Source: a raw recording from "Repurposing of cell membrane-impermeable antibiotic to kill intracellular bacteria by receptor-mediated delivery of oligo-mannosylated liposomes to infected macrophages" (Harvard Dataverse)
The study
The authors injected gentamicin-containing, DiD-labelled liposomes, with or without oligomeric mannose on their surface, into the hindbrain ventricle of live zebrafish larvae with fluorescent macrophages. Seven larvae were filmed: three control, four mannosylated.

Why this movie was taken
It is one control recording (fish 1, no surface sugar) in a set allowing the two formulations to be compared. The larva, Tg(mpeg1:Gal4-FF);Tg(UAS-E1b:nfsB.mCherry), received 1 nL at about 48 h post-fertilisation; no infection is described. Single view of head and yolk region, anaesthetised in agarose with PTU, fluorescence stereomicroscope. Magenta: macrophages (mCherry). Green: DiD (liposomes). Both have background haze; diffuse ventricular DiD probably bleeds into magenta, so white alone does not prove uptake. 144 frames, 10 min apart, 0 to 23 h 50 min; frame one is 1 h 20 min (archive) or 120 min (paper) after injection. 2.58 µm per pixel. Each frame is one automatically chosen best-focus plane of 10 over 486 µm, so cells may blur or vanish through focus alone. Fixed contrast, no bleaching correction. Inferred artefacts: slight shift at 5 h 20 min, blurring from about 18 h, jump and refocus near 22 h 40 min; black borders from alignment.

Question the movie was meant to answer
How are DiD and macrophages distributed over time, and do their signals coincide?

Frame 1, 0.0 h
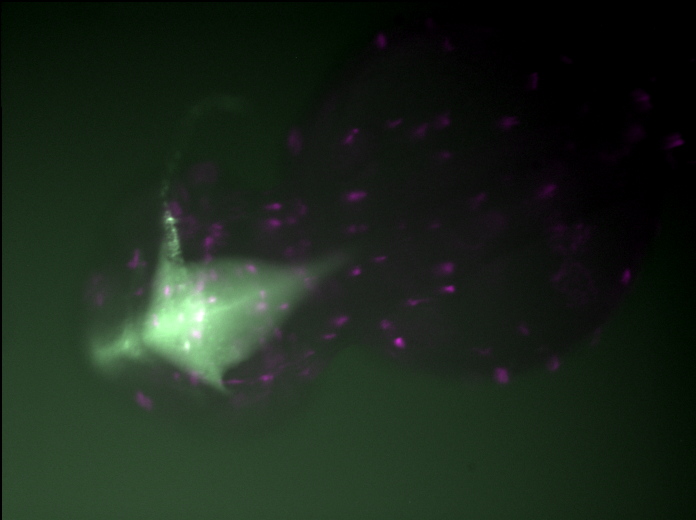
The hindbrain ventricle of this zebrafish larva is a fluid-filled cavity under a thin roof, joined through a narrow canal to the forward brain ventricles. At this age the spinal canal has been found to open mainly from the ventricle ahead of the midbrain, with the direct hindbrain opening forming only by 5 days [PMC4915066]. Macrophages, marked by mpeg1-driven mCherry, are embryonic phagocytes that at this age patrol the yolk surface, head tissues and brain, and can engulf particles. These liposomes lack mannose, so the movie probes baseline handling: whether they stay in the fluid, spread, or enter macrophages without that added ligand for mannose-binding receptors. DiD reports the liposome lipid, not the gentamicin.

One to two hours after injection, most DiD still fills the ventricle as a smooth pool, tracing its diamond shape, pointed lateral recesses and caudal taper. Fainter DiD beyond a narrow neck toward the front of the head shows that some liposomes reached the midbrain ventricle. Net fluid movement at about this age runs mostly the other way, into the hindbrain [PMC4915066], so the injected volume or slow mixing probably pushed them forward. Granular DiD at one lateral point, continuing as a faint trail, is probably aggregated or leaked material from the injection.

Macrophages are scattered over yolk and head as separate compact or elongated cells. Several lie over or within the ventricle, perhaps already drawn by the puncture or liposomes, though there is no pre-injection frame for comparison. Their pale overlap with DiD cannot yet separate uptake from superposition or bleed-through.

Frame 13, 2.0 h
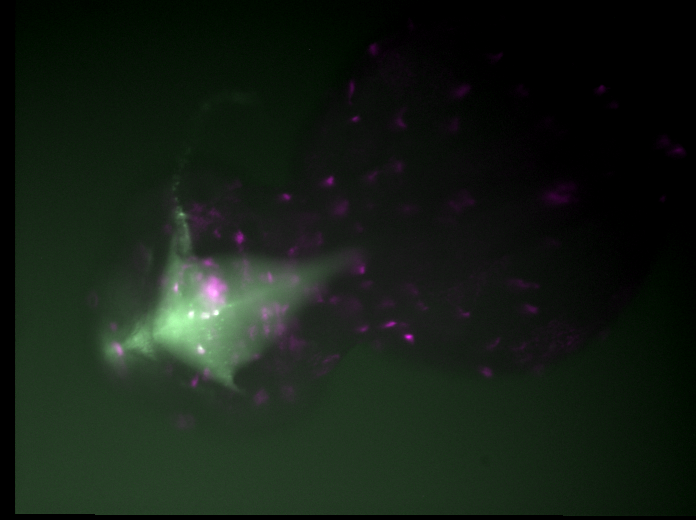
Macrophages are gathering at the hindbrain ventricle, while most DiD stays in the fluid. A faint mCherry patch on one side of the midline becomes a compact body by about 40 min, then grows into a lobed mass roughly 75 µm across by about 1.7 h, so phagocytes are probably joining one another there. Its softer outline at 2 h may be defocus. The puncture, damaged tissue or settled liposomes could attract them; the movie cannot tell which, or whether they lie on the roof or inside. Another macrophage, probably one cell followed through, moves from the side of the head to overlie the forward DiD pool.

The mass shows mainly mCherry, so gathering does not mean heavy liposome uptake. Small bright DiD spots stand out near the midline, and the brightest has kept its place since about 0.3 h. Relative to DiD, mCherry in the largest spots is about twice as strong as in the granular injection material, so bleed-through alone does not explain it. Loaded macrophages, or macrophages lying on aggregates, fit better, while tiny specks without that excess are probably free aggregates. The pool keeps its shape, and its slight dimming could be bleaching or focus rather than clearance. Yolk macrophages keep changing position, consistent with continued patrolling.

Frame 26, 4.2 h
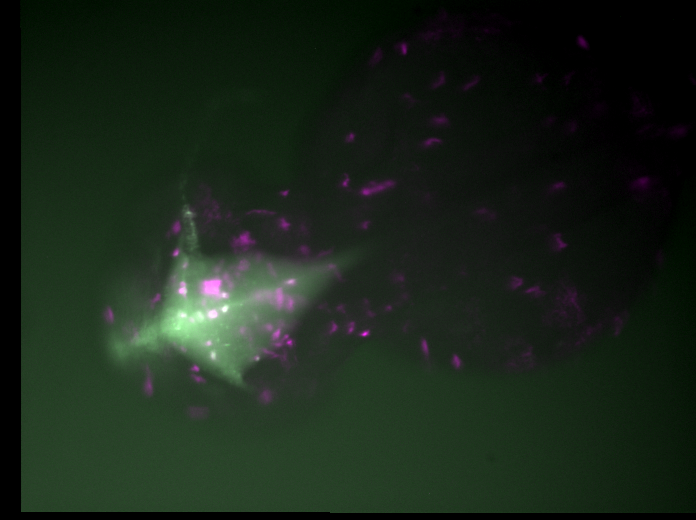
Macrophages keep holding at the hindbrain ventricle, and a few sites now carry both signals, although most DiD is still in the fluid. The large mass beside the midline stays put for over two hours, changing from lobed to a compact block without clearly enlarging, so its early growth seems to have levelled off. It remains mostly mCherry, and its softening around 3 to 3.5 h is probably defocus.

The bright midline DiD spots persist in much the same places, which suits sessile loaded cells or stuck aggregates. By 4.2 h some midline bodies, and one near a lateral recess, are cell-sized with strong mCherry, making uptake more plausible there, but sharper focus on this plane could also reveal them.

Not every contact leads to retention: the macrophage over the forward pool moves off by about 2.7 h, elongated and with no obvious DiD. The pool keeps its outline, so no bulk clearance is evident.

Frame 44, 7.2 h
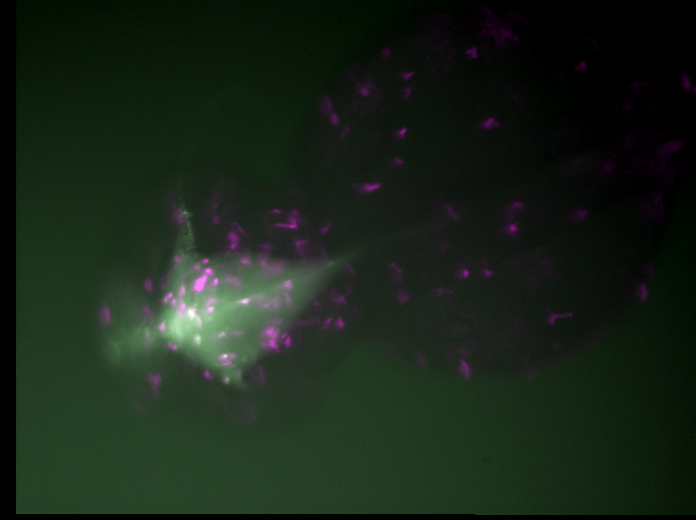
The macrophage gathering at the hindbrain ventricle is growing and reorganising. About 30 distinct mCherry bodies now overlie the ventricle, roughly double the first hour, while the number elsewhere on head and yolk rises only slightly, so cells are probably being recruited here. The large mass beside the midline holds until about 5.7 h, then by 6.2 h gives way to several cell-sized bodies, and by 7.2 h one elongated body remains, ringed by smaller ones. This supports a cluster of phagocytes, now probably loosening as cells crawl apart, though loss of some cells or a change of focal plane could contribute.

One bright DiD spot that had stayed near the midline now travels: between about 4.8 and 6.2 h it moves some 75 µm to a lateral recess, with mCherry coinciding throughout and too strong for bleed-through. A stuck aggregate would not crawl, so this is probably a macrophage carrying liposomes, although label attached to its surface would look the same. At the recess, small mCherry bodies gather from about 6.7 h around DiD specks that mostly lack such excess mCherry and are probably uningested aggregates.

Many macrophages still show little distinct DiD. The front pool dims while the ventricle keeps its DiD-filled outline, so macrophages have not cleared the bulk.

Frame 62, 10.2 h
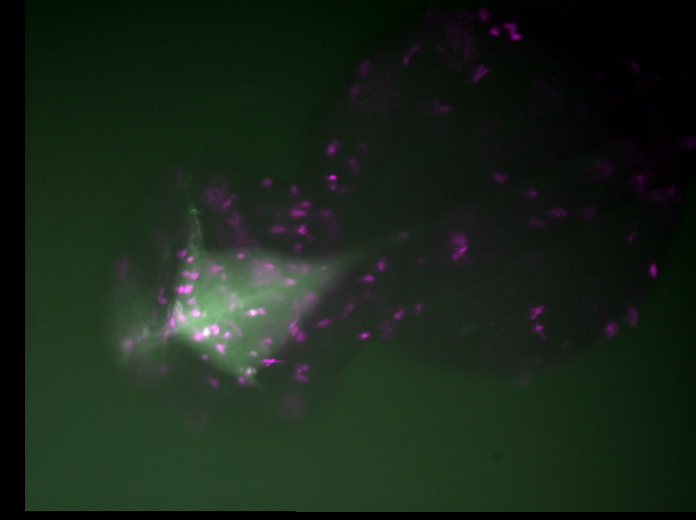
Macrophages are now concentrating at the front of the hindbrain ventricle, and several of them there carry DiD. Between about 7.7 and 8.7 h, bodies carrying both signals draw together beside the neck to the midbrain ventricle. The clump splits in two by 9.2 h, and by 10.2 h distinct, cell-sized bodies are strung along that side. DiD that keeps to cell-sized bodies through this reshuffling suits loaded macrophages better than stuck aggregates. It does not prove uptake, because against this bright pool the clump's mCherry is only a little above what bleed-through would give.

The remains of the older mass shrink to a small body by about 8.2 h. By 10.2 h, mostly mCherry-only cells line the front margin toward the lateral recess, perhaps crawling along the ventricle wall.

The brightest DiD at the front fades by roughly a fifth while the middle and caudal pool hardly change. Bleaching alone should not flatten it so locally; uptake, fluid mixing or focus could. The pool keeps its outline, and DiD spots persist at the opposite recess with macrophages alongside, so most liposomes probably remain free.

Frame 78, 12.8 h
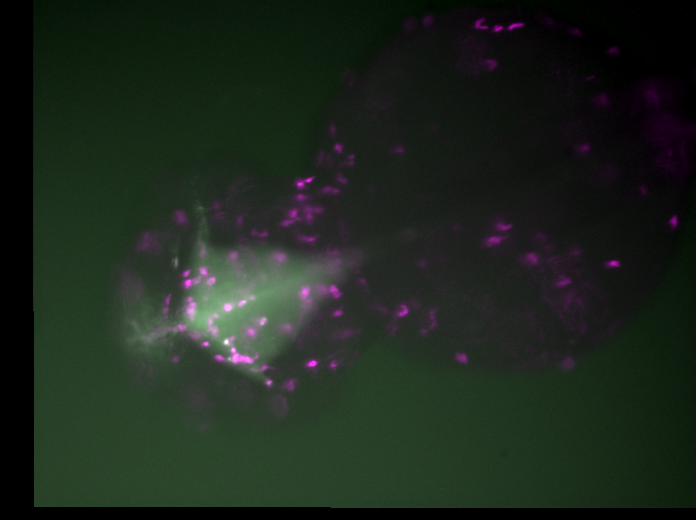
Macrophages are shifting their main gathering from the neck toward one lateral recess of the hindbrain ventricle. A dense group at the neck around 10.7 h thins out, while a clump nearer the recess lengthens by 12.0 h into a chain along the ventricle edge, loosens, then packs into a short row by 12.8 h. Such repeated regrouping suits motile cells exploring a surface, possibly drawn by liposome debris or by one another.

Bright compact DiD spots travel with this gathering: one sits against the row at 12.8 h, and the recess tip holds a body with both signals. Uptake by some cells is therefore plausible, yet most of the row shows mainly mCherry.

A DiD-bright body leaves the ventricle's front margin near the neck at about 10.8 h and moves roughly 100 µm along and just outside that margin by 12.8 h, at times 35 µm in 10 min. Such travel, while neighbouring tissue marks stay fixed, suits a phagocyte carrying liposomes rather than a stuck aggregate. Its mCherry is hard to separate from bleed-through at first, but from about 12.5 h a matching mCherry spot sits on it, so a macrophage with modest reporter is likely; another phagocyte in contact remains possible. The pool keeps its outline, brightest along the midline, where the fluid may be deepest, so much of the DiD still appears to be in the fluid.

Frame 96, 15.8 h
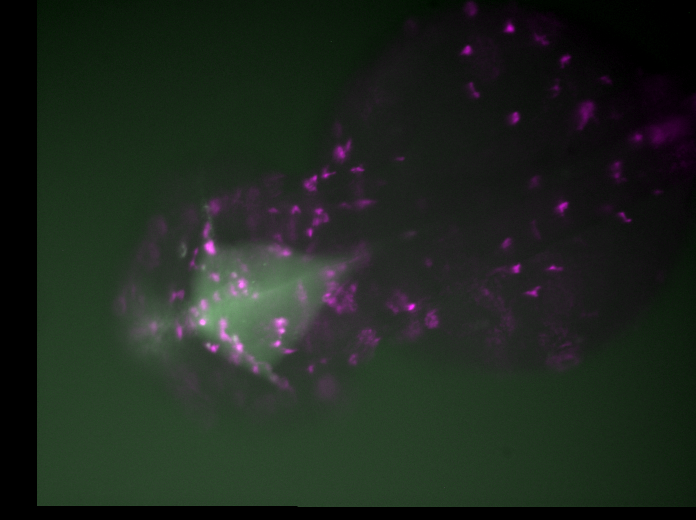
Macrophages keep regrouping over the hindbrain ventricle rather than settling into one lasting cluster. The packed row near the recess loosens by 13.3 to 13.8 h, tightens again by 14.8 h, then spreads by 15.8 h into a chain along the ventricle edge to the recess tip. A separate short stack stands deeper over the pool, and others gather at the opposite recess, where a bright mCherry body appears from about 14.3 h.

The bright DiD spot beside the row coincides with a cell-sized mCherry body by 13.8 h, and DiD-bright bodies remain in this regrouping population through 15.3 h. That strengthens the case for uptake by a few cells, though I cannot trace one cell throughout. Tiny DiD specks with no obvious mCherry are probably uningested aggregates.

The DiD-bright body outside the front margin moves a further 40 µm or so by about 14.5 h, then almost stops. It is compact and brightest at 14.5 to 14.8 h, with mCherry on the same spot and stronger than bleed-through would give, which favours a loaded macrophage. By 15.8 h both signals look ring-like, as defocus would make them. Yolk macrophages disperse from an edge row, consistent with patrolling. The pool keeps its outline, so bulk clearance is still not evident.

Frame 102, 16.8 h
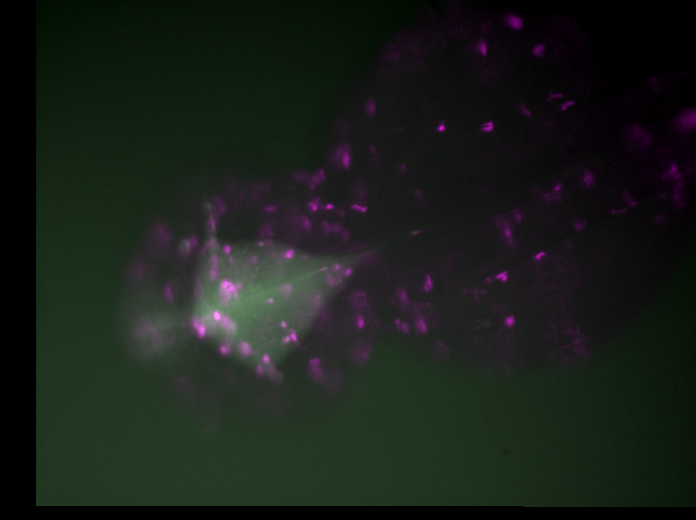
Macrophages over the hindbrain ventricle remain highly motile, and their gatherings form and dissolve within 10 to 20 minutes. The chain along the ventricle edge bunches toward the neck by 16.0 h. At 16.2 h cells also line up across the front of the pool, then break into separate bodies. Another column forms by 16.5 h, and by 16.8 h part of it has drawn into a compact clump, leaving spaced cells along the edge. Such brief contacts suggest cells crawling over a shared surface rather than a stable aggregate, though focus changes may hide some of them. A cluster outside the caudal edge also loosens into single cells.

Near the neck, a pale DiD-rich patch now surrounds or underlies bright mCherry bodies. Uptake there is plausible, but the patch's diffuse edge also suits label in fluid or out-of-focus cells. The ring-like DiD body outside the front margin becomes a soft filled spot beside an mCherry body, so the ring was possibly a focus effect; contact alone does not show transfer. The pool keeps its outline, with tiny free-looking DiD specks persisting.

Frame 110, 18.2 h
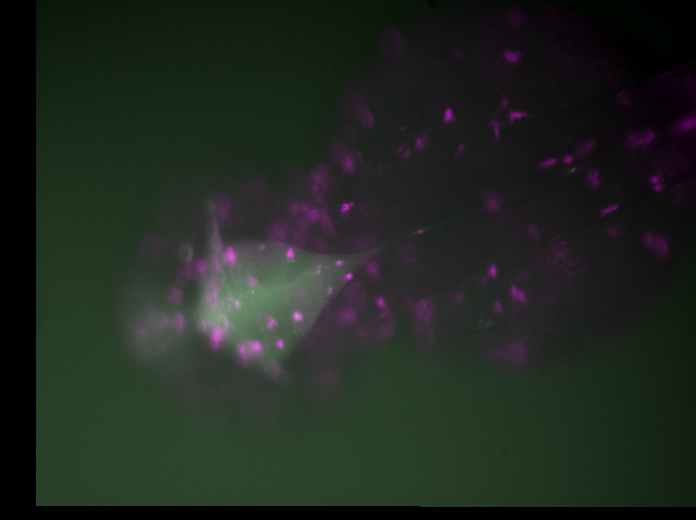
Macrophages at the front of the hindbrain ventricle are again regrouping and then thinning out. The clump there loosens into a column by 17.0 h, shows as one bright compact body at 17.3 h, then stretches out again and leaves only faint mCherry by 18.2 h, though defocus probably hides some cells. On the caudal side of the recess, a small group draws out into a short chain at 17.7 h; a single compact body remains at 18.0 h, perhaps cells packing together or one elongated cell rounding up.

The DiD-bright body outside the front margin looks ring-like again, and pale rings also appear near the neck and recess tip as focus softens. Defocus is thus the likelier cause, and these rings are not evidence of label around a cell interior.

Beyond the caudal taper, an elongated body with mCherry and some DiD stays nearly fixed, possibly a macrophage in or over the spinal canal. Tiny DiD specks persist in the pool, whose outline is unchanged, so bulk clearance remains undetected.

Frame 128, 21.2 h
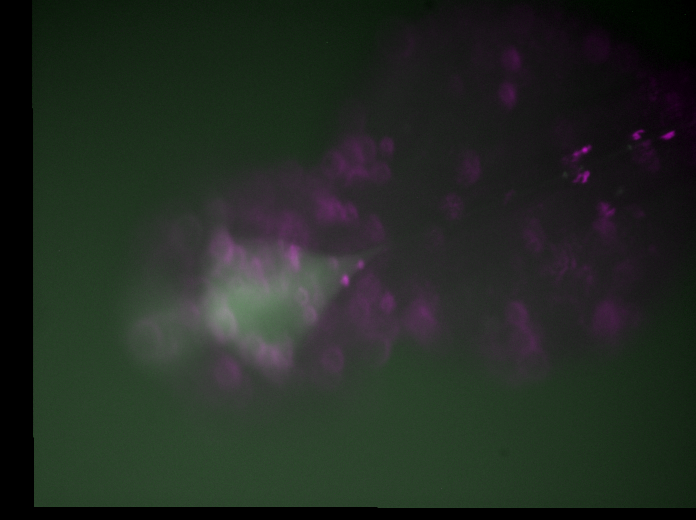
Macrophages are still present throughout the head and around the hindbrain ventricle, but the focal plane has left most of them, so their apparent thinning and the loss of tiny DiD specks by about 19.7 h are not evidence of departure or uptake. The elongated body beyond the caudal taper likewise fades in place into a faint ring, which suits defocus better than migration.

Where focus holds, cells still move. One or two compact mCherry bodies stay at the caudal taper, and by 21.2 h the brighter one lies slightly forward along the ventricle edge. Farther back, trunk macrophages form a row along the midline from about 18.7 to 20.7 h, then sit in short, separate groups by 21.2 h, perhaps after crawling along the spinal cord or overlying tissue. A thin DiD line runs from the caudal taper toward this region, and the brightest DiD speck lies on its course and keeps its place while the macrophages shift. That speck shows no mCherry beyond bleed-through, so it is probably a free liposome aggregate that reached the trunk along the spinal canal rather than a labelled macrophage.

The ventricular and forward pools persist, so bulk clearance remains undetected.

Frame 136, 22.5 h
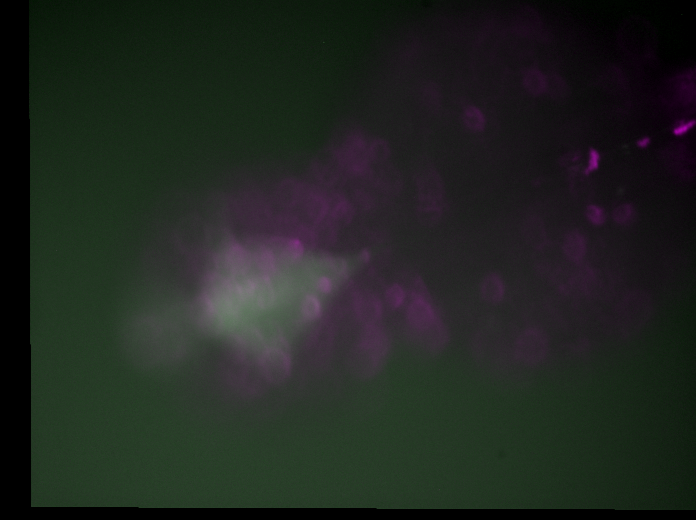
Trunk macrophages crawl and change shape along the midline, and the nearby DiD does not move with them. Two short groups draw out by 21.8 h into four elongated bodies in a line, suggesting cells guided along a tissue boundary, perhaps beside the spinal cord. By 22.3 h the front pair has become compact and lies side by side, and at 22.5 h one bright body stands across the line with a faint neighbour, probably from overlap, one cell turning, or loss of focus.

Faint DiD specks beside them stay nearly fixed while these cells shift. This weakens the earlier suggestion that macrophages carry them and favours stuck liposome aggregates, or unlabelled or sessile cells.

Off the midline, a blurred mCherry patch becomes two adjacent bodies by 22.3 h that then separate, more likely two overlapping cells parting than a division. Compact bodies still lie along the ventricle's caudal edge, though defocus prevents judging uptake, and the DiD pool keeps its outline.

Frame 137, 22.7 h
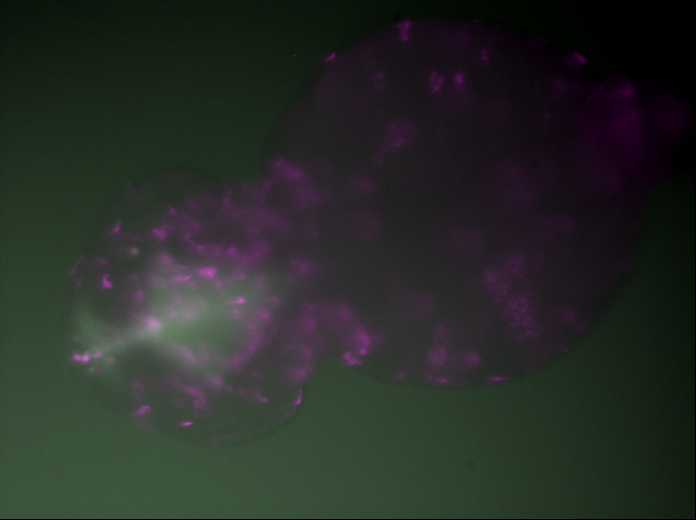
Macrophages remain numerous throughout the head nearly a day into recording, which confirms that their earlier fading was loss of focus, not departure. The sudden return of sharp, elongated and irregular cells around the ventricle, and along the head and yolk margins, comes from a refocus at a different depth, so it is not a burst of recruitment. The trunk row drops out for the same reason.

DiD still occupies the ventricular system: a hazy hindbrain pool narrows through the neck into a thin forward channel that flares near the front of the head, consistent with liposomes held in connected brain ventricles. The pool's softer outline here cannot be read as clearance.

A compact body at the neck carries both signals, with more mCherry than bleed-through from the bright DiD there would give, so uptake is plausible, but this blurred view could merge neighbours. Several mCherry bodies gather at the front end, close to small DiD specks, perhaps sampling debris. Many other macrophages show no distinct DiD, so widespread heavy uptake is not evident. An isolated DiD-rich spot lies just where the body outside the ventricle's front margin was last seen before focus failed, so it is probably the same one, still in place and carrying both signals.

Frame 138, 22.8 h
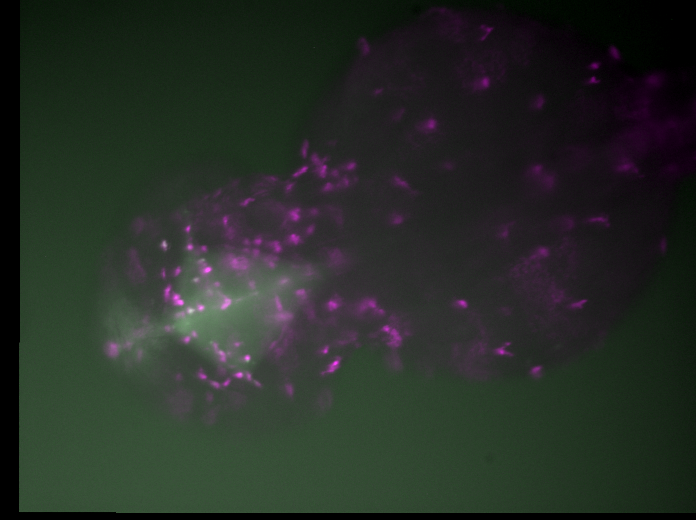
Macrophages still line the hindbrain ventricle about a day after injection. A dorsal-looking focal plane now shows many compact mCherry bodies along its front margin, midline and both lateral recesses, including a curved chain of elongated cells beside one recess. So many appearing within 10 minutes reflects the shift and refocus, not recruitment, and cell movement cannot be measured across this jump.

The blurred body at the neck now resolves into separate mCherry bodies and a small DiD-bright spot. That spot still carries more mCherry than bleed-through would give, so one loaded cell there remains plausible although its neighbours are mostly mCherry alone. The isolated DiD-rich spot outside the front margin, probably the body that left the margin near 10.8 h, is compact and cell-sized, with strong mCherry on the same spot. Lying away from the pool, where bleed-through and overlap are least likely, it is the better uptake candidate.

Most macrophages still show little distinct DiD, while the pool fills its diamond outline and a thin midline streak runs caudally. Much liposome lipid therefore probably remains in the ventricle outside macrophages.

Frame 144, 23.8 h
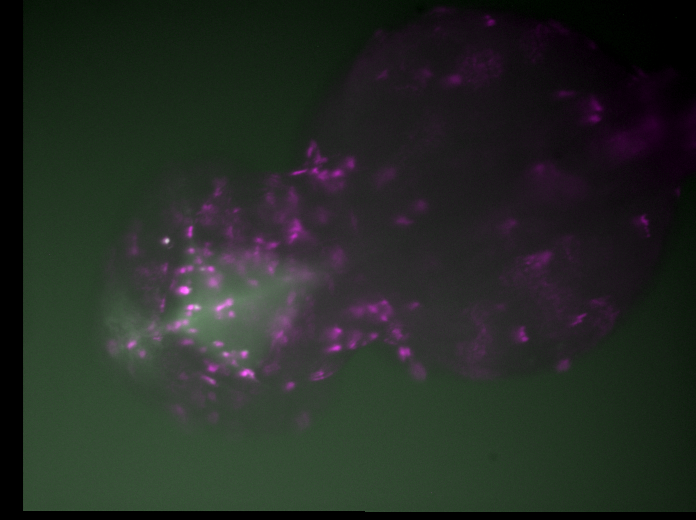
Macrophages stay motile to the end of the recording, still reshaping and regrouping over a ventricle that holds most of the visible DiD. One cell-sized body over the midline shortens from elongated to compact by about 23.2 h, stays nearly in place, then extends again by 23.8 h beside a smaller neighbour, probably a cell probing locally, though overlapping cells could look similar. The curved chain at the recess breaks into small groups by 23.2 h, while macrophages on the side of the head bunch at 23.5 h and string out by 23.7 h. The fading of that string, and the sharper cells at the front of the head at 23.8 h, suit a focus change.

The DiD-rich spot outside the front margin barely moves, and its mCherry stays on the same spot to the last frame, stronger than bleed-through would give. A single loaded macrophage explains this best, though a macrophage wrapped tightly around an aggregate would look alike. A spot near the neck also keeps both signals, while some specks near the recess show DiD alone. Most macrophages lack distinct DiD, and the pool keeps its outline: gathering is clear here, and uptake is likely in a few cells but not widespread.

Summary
The hindbrain ventricle acts as a fluid reservoir for the liposomes, continuous with the forward brain ventricles, while motile macrophages patrol its boundary and the surrounding tissues. At 0 h, DiD fills the diamond-shaped cavity and extends through the neck, with granular material in one lateral recess and scattered macrophages nearby. A phagocyte mass forms beside the midline within about 2 h, holds until about 5.7 h, then breaks up. Distinct macrophages over the ventricle roughly double, from about 14 to 30, by 5 to 7 h, with little rise elsewhere. Gatherings shift to the neck by 7.7 to 10.2 h and toward the opposite recess by 12.8 h, then form and dissolve within 10 to 20 minutes around 16 to 17 h. Two other control larvae also gather phagocytes over the ventricle in the first hours. The puncture, liposomes or debris may attract them; without an uninjected comparison the cause is unknown. Focus loss hides most macrophages from about 18 h, and refocusing near 22.7 h shows many still around the ventricle. The pool keeps its outline to 23.8 h but dims unevenly: by 17.3 h the front has lost about half its signal and the caudal part about a sixth. Uniform bleaching would not do that, so mixing, local uptake or focus contributes. Much of the lipid probably remains outside macrophages.

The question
The movie answers this partly. Distribution is fairly clear: DiD stays mainly in the ventricles (0, 7.2, 16.8 and 23.8 h), while macrophages are spread over head and yolk and repeatedly gather at the ventricle's front, midline and recesses. The signals coincide only locally. Granular injection material shows how much mCherry bleed-through adds, and some cell-sized DiD bodies carry about twice that. Two of them travel: one about 75 µm to a recess at 4.8 to 6.2 h, another from the front margin to outside it at 10.8 to 14.5 h, its mCherry clear from 12.5 h. These are the best candidates for loaded macrophages; the neck clump at 7.7 to 10.2 h is weaker evidence. Many macrophages show no distinct DiD. Projection through depth and focus changes leave ingestion unproven, and 18.2 to 22.5 h cannot settle it. One control fish cannot show what mannose changes, and DiD cannot report gentamicin delivery.

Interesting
First, granular DiD in one recess fades in place, its brightest granule losing about two thirds of its contrast by 6 h, when few macrophages overlie it; a string of them occupies the tract only at about 14 to 16 h. Removal by that string is therefore unlikely to explain most of the loss; bleaching, dispersal or earlier brief visits could. Confidence is moderate. Confocal stacks with bleaching controls, with and without macrophage depletion, would test this.

Second, macrophage clusters repeatedly assemble and dissolve, which suggests short-lived local cues or cell-to-cell recruitment. I am fairly confident of the regrouping, but not of its cause. Volumetric tracking every minute, with uninjected, buffer-injected and empty-liposome larvae, would separate puncture from particle effects.

Third, a DiD-rich body leaves the ventricle's front margin at about 10.8 h, travels roughly 140 µm by 14.5 h, then lodges outside it, still in much the same place with mCherry on the same spot at 23.8 h. It is probably a loaded phagocyte that carried liposomes out of the ventricle and became sessile. Confidence is moderate; a membrane label, a neutrophil reporter and three-dimensional tracking would show whether the lipid is inside it.

